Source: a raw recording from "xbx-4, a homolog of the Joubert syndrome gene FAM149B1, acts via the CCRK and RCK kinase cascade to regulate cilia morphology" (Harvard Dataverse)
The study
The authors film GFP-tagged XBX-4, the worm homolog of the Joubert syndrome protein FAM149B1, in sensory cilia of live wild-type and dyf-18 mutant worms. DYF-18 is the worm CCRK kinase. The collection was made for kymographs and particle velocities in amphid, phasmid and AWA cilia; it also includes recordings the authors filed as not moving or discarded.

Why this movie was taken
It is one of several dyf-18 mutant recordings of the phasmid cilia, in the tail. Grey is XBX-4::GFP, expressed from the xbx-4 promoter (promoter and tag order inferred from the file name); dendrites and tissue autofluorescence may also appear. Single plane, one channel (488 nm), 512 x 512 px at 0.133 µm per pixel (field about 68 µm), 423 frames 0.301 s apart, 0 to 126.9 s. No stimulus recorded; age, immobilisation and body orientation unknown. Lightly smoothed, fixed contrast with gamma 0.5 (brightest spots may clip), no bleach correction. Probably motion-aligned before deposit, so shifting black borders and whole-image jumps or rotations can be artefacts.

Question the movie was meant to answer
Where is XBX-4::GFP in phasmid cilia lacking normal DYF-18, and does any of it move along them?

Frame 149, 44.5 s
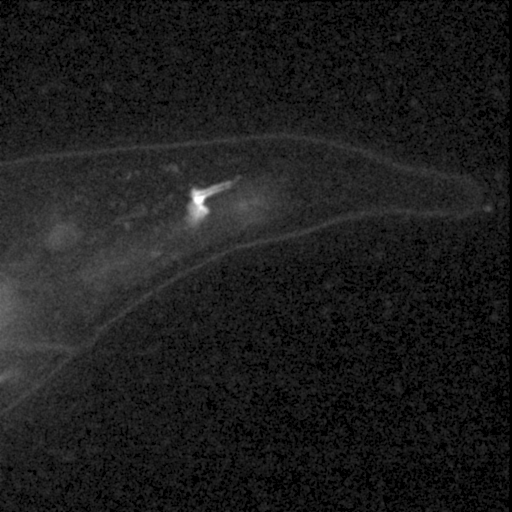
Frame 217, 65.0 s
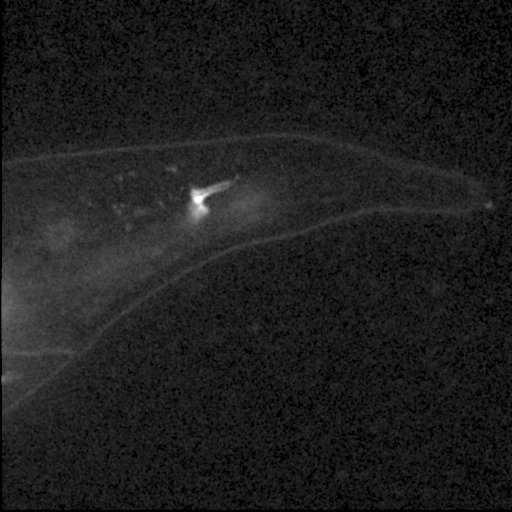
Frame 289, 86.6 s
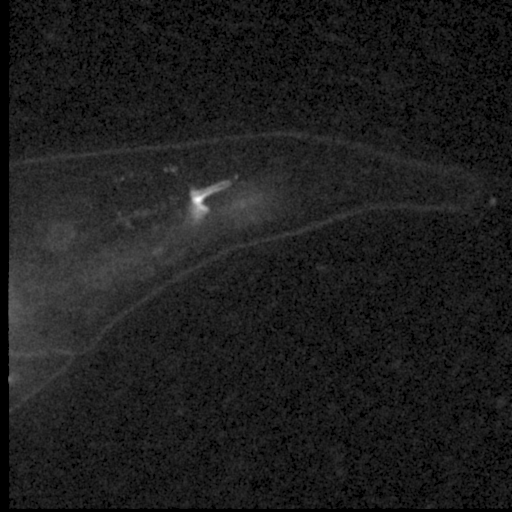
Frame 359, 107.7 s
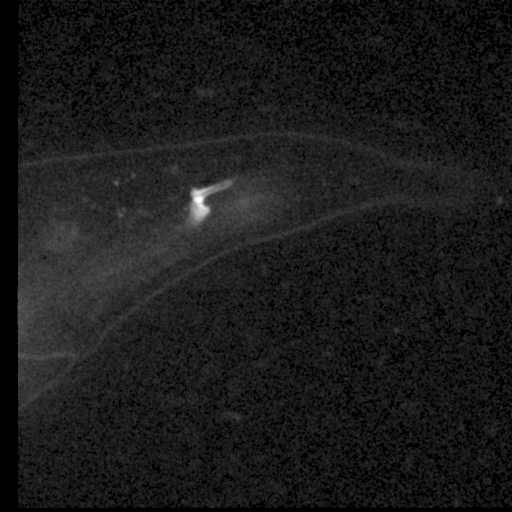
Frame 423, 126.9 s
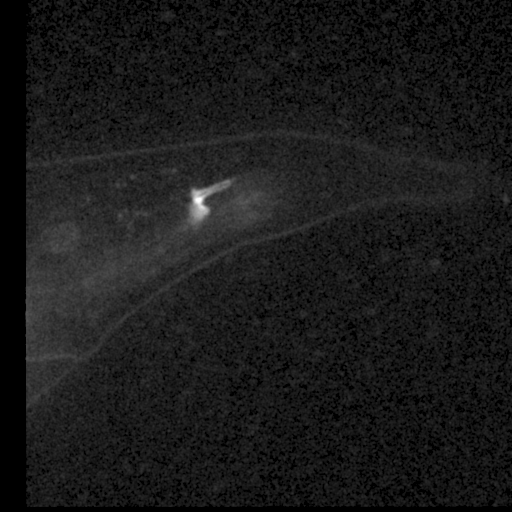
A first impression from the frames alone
XBX-4 peaks move tipward at one slow speed, with no speed-up in the distal cilium. The notes track outward peaks at 51-56, 67.5-71.5, 103-107.5 and 115-122 s, all at about 0.45-0.6 µm/s, including one that reaches almost 5 µm out. In wild-type worm cilia, trains normally run faster distally, where OSM-3 takes over from kinesin-II, and kinesin-II alone is slow. A uniformly slow speed would fit XBX-4 staying with kinesin-II into the distal cilium when CCRK signalling is lost, by analogy with effects known for the related kinase pathway (DYF-5). The alternative is that XBX-4 rides ordinary trains and only the slow ones are bright enough to follow. The motor assignment is inference. The peaks are only 10-20% above the shaft and few in number.

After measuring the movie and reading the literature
XBX-4 moves slowly in three dyf-18 movies
In three of four movies of worms lacking normal DYF-18 kinase, a GFP-tagged cilium protein moved toward the cilium tip more slowly than in two movies of normal worms, clearly so in two of the three, but the data cannot show whether a speed-up near the tip is missing.

Phasmid cilia are built by trains of cargo that two kinesins carry from base to tip. The first reader saw XBX-4::GFP peaks move outward at one slow speed in a dyf-18 (CCRK) mutant and proposed that kinesin-II was pulling them into the distal cilium.

The decisive test for the second half of that claim is missing. The bulk fit could not see an injected acceleration. A single-train fit caught 47-82% of accelerations and wrongly called 15-20% of uniform 0.45 µm/s trains. With it, 3 of 10 tracks were faster distally, 6 slower and 1 neither. A single speed also fitted 3 of 4 wild-type lines best, so absence of acceleration does not mark the mutant. The tracked stretch is probably mostly middle segment, where slow movement is expected (inference). There is no motor label.

The peaks themselves are there. A detector without seed times recovered 4 of 4 reader events on the upper shaft, at 0.5-0.6 µm/s, within 11 trains on two shafts spanning 0.3-0.7. Its threshold partly comes from the retrograde scores; a threshold-free comparison also favours outward movement, by 1.9-2.9 times at 2.5-4.5 µm. An earlier null that included focus jumps did not separate the upper tracks.

Slowness recurs in 3 of 4 dyf-18 movies, counting this one: line medians 0.20-0.60 µm/s, against 0.65-1.20 in two wild-type movies. Pooled, 2 of 34 mutant and 16 of 18 wild-type trains reached 0.7 µm/s, though trains within a cilium are not independent. Against this: dyf-18_160 had no detections and one wild-type-like bulk estimate; this movie's lower shaft (0.60) barely differs from one wild-type line (0.65); and injected fast trains were misread as slow in two mutant movies. The genotype difference is therefore carried mainly by dyf-18_190 and dyf-18_161. Paths were not drawn blind.

Single-plane data with no projection, corrected drift and common filters make an imaging cause of the peaks unlikely. The cause of the slowing is untested: motor regulation, general health or session conditions all remain. Speeds of 0.20-0.25 in two movies fall below the quoted in-vivo kinesin-II value of about 0.5, which does not favour ordinary kinesin-II alone.

The ground is known. The record says the authors quantified particle velocities, but the paper was not readable. The nearest opened paper, PMC9454703, reviews this kinase pathway and kinesin-2; titles in reference lists report reduced kinesin-2 speed in dyf-5 mutants and kinesin-2 regulation by MAK and CCRK kinases. What is left is a modest, ordinary observation.

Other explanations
1) XBX-4 stays with kinesin-II into the distal cilium (first reader): about 20%. For: about 0.5 µm/s here is near the quoted in-vivo kinesin-II speed; only 3 of 10 tracks fitted faster distally. Against: mostly middle segment sampled (inference), other dyf-18 movies slower still, no motor marker, low power.
2) Ordinary trains, only slow bright ones followed: about 20% for the genotype difference, about 35% for this movie alone. For: the injection failures; the lower-shaft overlap with wild type. Against: clipping bright fluctuations left this movie's estimates within 0.05 µm/s; the same detector, which covers up to 1.5 µm/s, found 16 of 18 wild-type trains at 0.7 or above; injected 0.3-0.45 trains were recovered correctly in both genotypes.
3) Foreshortened tilted cilia: about 5%. A 2-4x slowing would need a steep tilt, yet about 5 µm stays in focus in one plane (inference).
4) Drift or alignment artefact: under 3%. Residual drift is about 0.03 µm/s (estimated from the sawtooth) and was corrected. Focus jumps at 17 and 90 s are real and were masked.
5) Animal health, anaesthetic, temperature or session differences: about 15%, not testable.
The percentages overlap and need not sum to 100.

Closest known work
NEAREST OPENED: PMC9454703 (passages), review: DYF-18 loss gives longer cilia, a phenotype similar to RCK loss, and RCK phosphorylates heterotrimeric kinesin-2 (shown in mammals and Chlamydomonas). Same: pathway and transport. Left over here: XBX-4 train speeds in individual dyf-18 phasmid movies; the record indicates the authors quantified such velocities.
PMC9391949 (opened): DYF-18 acts upstream of DYF-5; middle segments of ADL cilia are longer in dyf-18; XBX-4 regulates DYF-18. No velocities.
PMC7018031 (passages): kinesin-II about 0.3 µm/s in vitro, about 0.5 in vivo; no kinase mutants.
PMC11217292 (passages): dyf-5 mutations suppress hyperactive OSM-3; different question.
PMC12237634 (passages): review citing DYF-5 effects on train turnaround and tubulin unloading.
PMC3555793 (opened): mammalian MOK knockdown speeds IFT, the opposite direction; MRK knockdown has no effect.
PMC13126320 (passages): xbx-4 behaviour, no transport data shown in the passages.
NEAREST BY TITLE ONLY, not opened: Yi, Xie and Ou 2018, MAK and CCRK kinases regulate kinesin-2 motility in C. elegans (reference list; no PMC id); Burghoorn 2007, PMC1855366, DYF-5 mutation affects docking and undocking of kinesin-2 motors and reduces their speed (a check unavailable; title). PMC12086565 and PMC9407615 unavailable.

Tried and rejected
Bulk slant stacks as an acceleration test: rejected, injected acceleration not recovered. Corridor ridge fits: follow the seed slope, not relied on; they gave 0.40-1.27 µm/s, including an upper track near 85 s at 0.52 then 2.01. First single-train null: adverse, contaminated by focus jumps; replaced after seeing it by the masked, common-mode-subtracted detector, so that choice is post hoc.
Could processing have made it? Single plane, no projection. The deposit was smoothed by 0.8 px; I undid the gamma, averaged 5 samples over about 2 px of width, smoothed time by 1 frame and divided by a running baseline (sigma about 6 s). The same was done in both genotypes, but the baseline changes some dyf-18_190 values. Whole-pixel alignment residue was corrected. All 423 main frames entered the kymographs; 6 s either side of each jump was dropped in a check, and wt_205 after frame 295 was dropped because of a focus event, both chosen after viewing kymographs. Clipping is about 26 pixels per frame in the main movie. The two shafts lie about 0.5 µm apart and can cross-talk (detections at 116.8 and 117.7 s may be one train); the wt_228 lines merge distally. No identical successive frames.

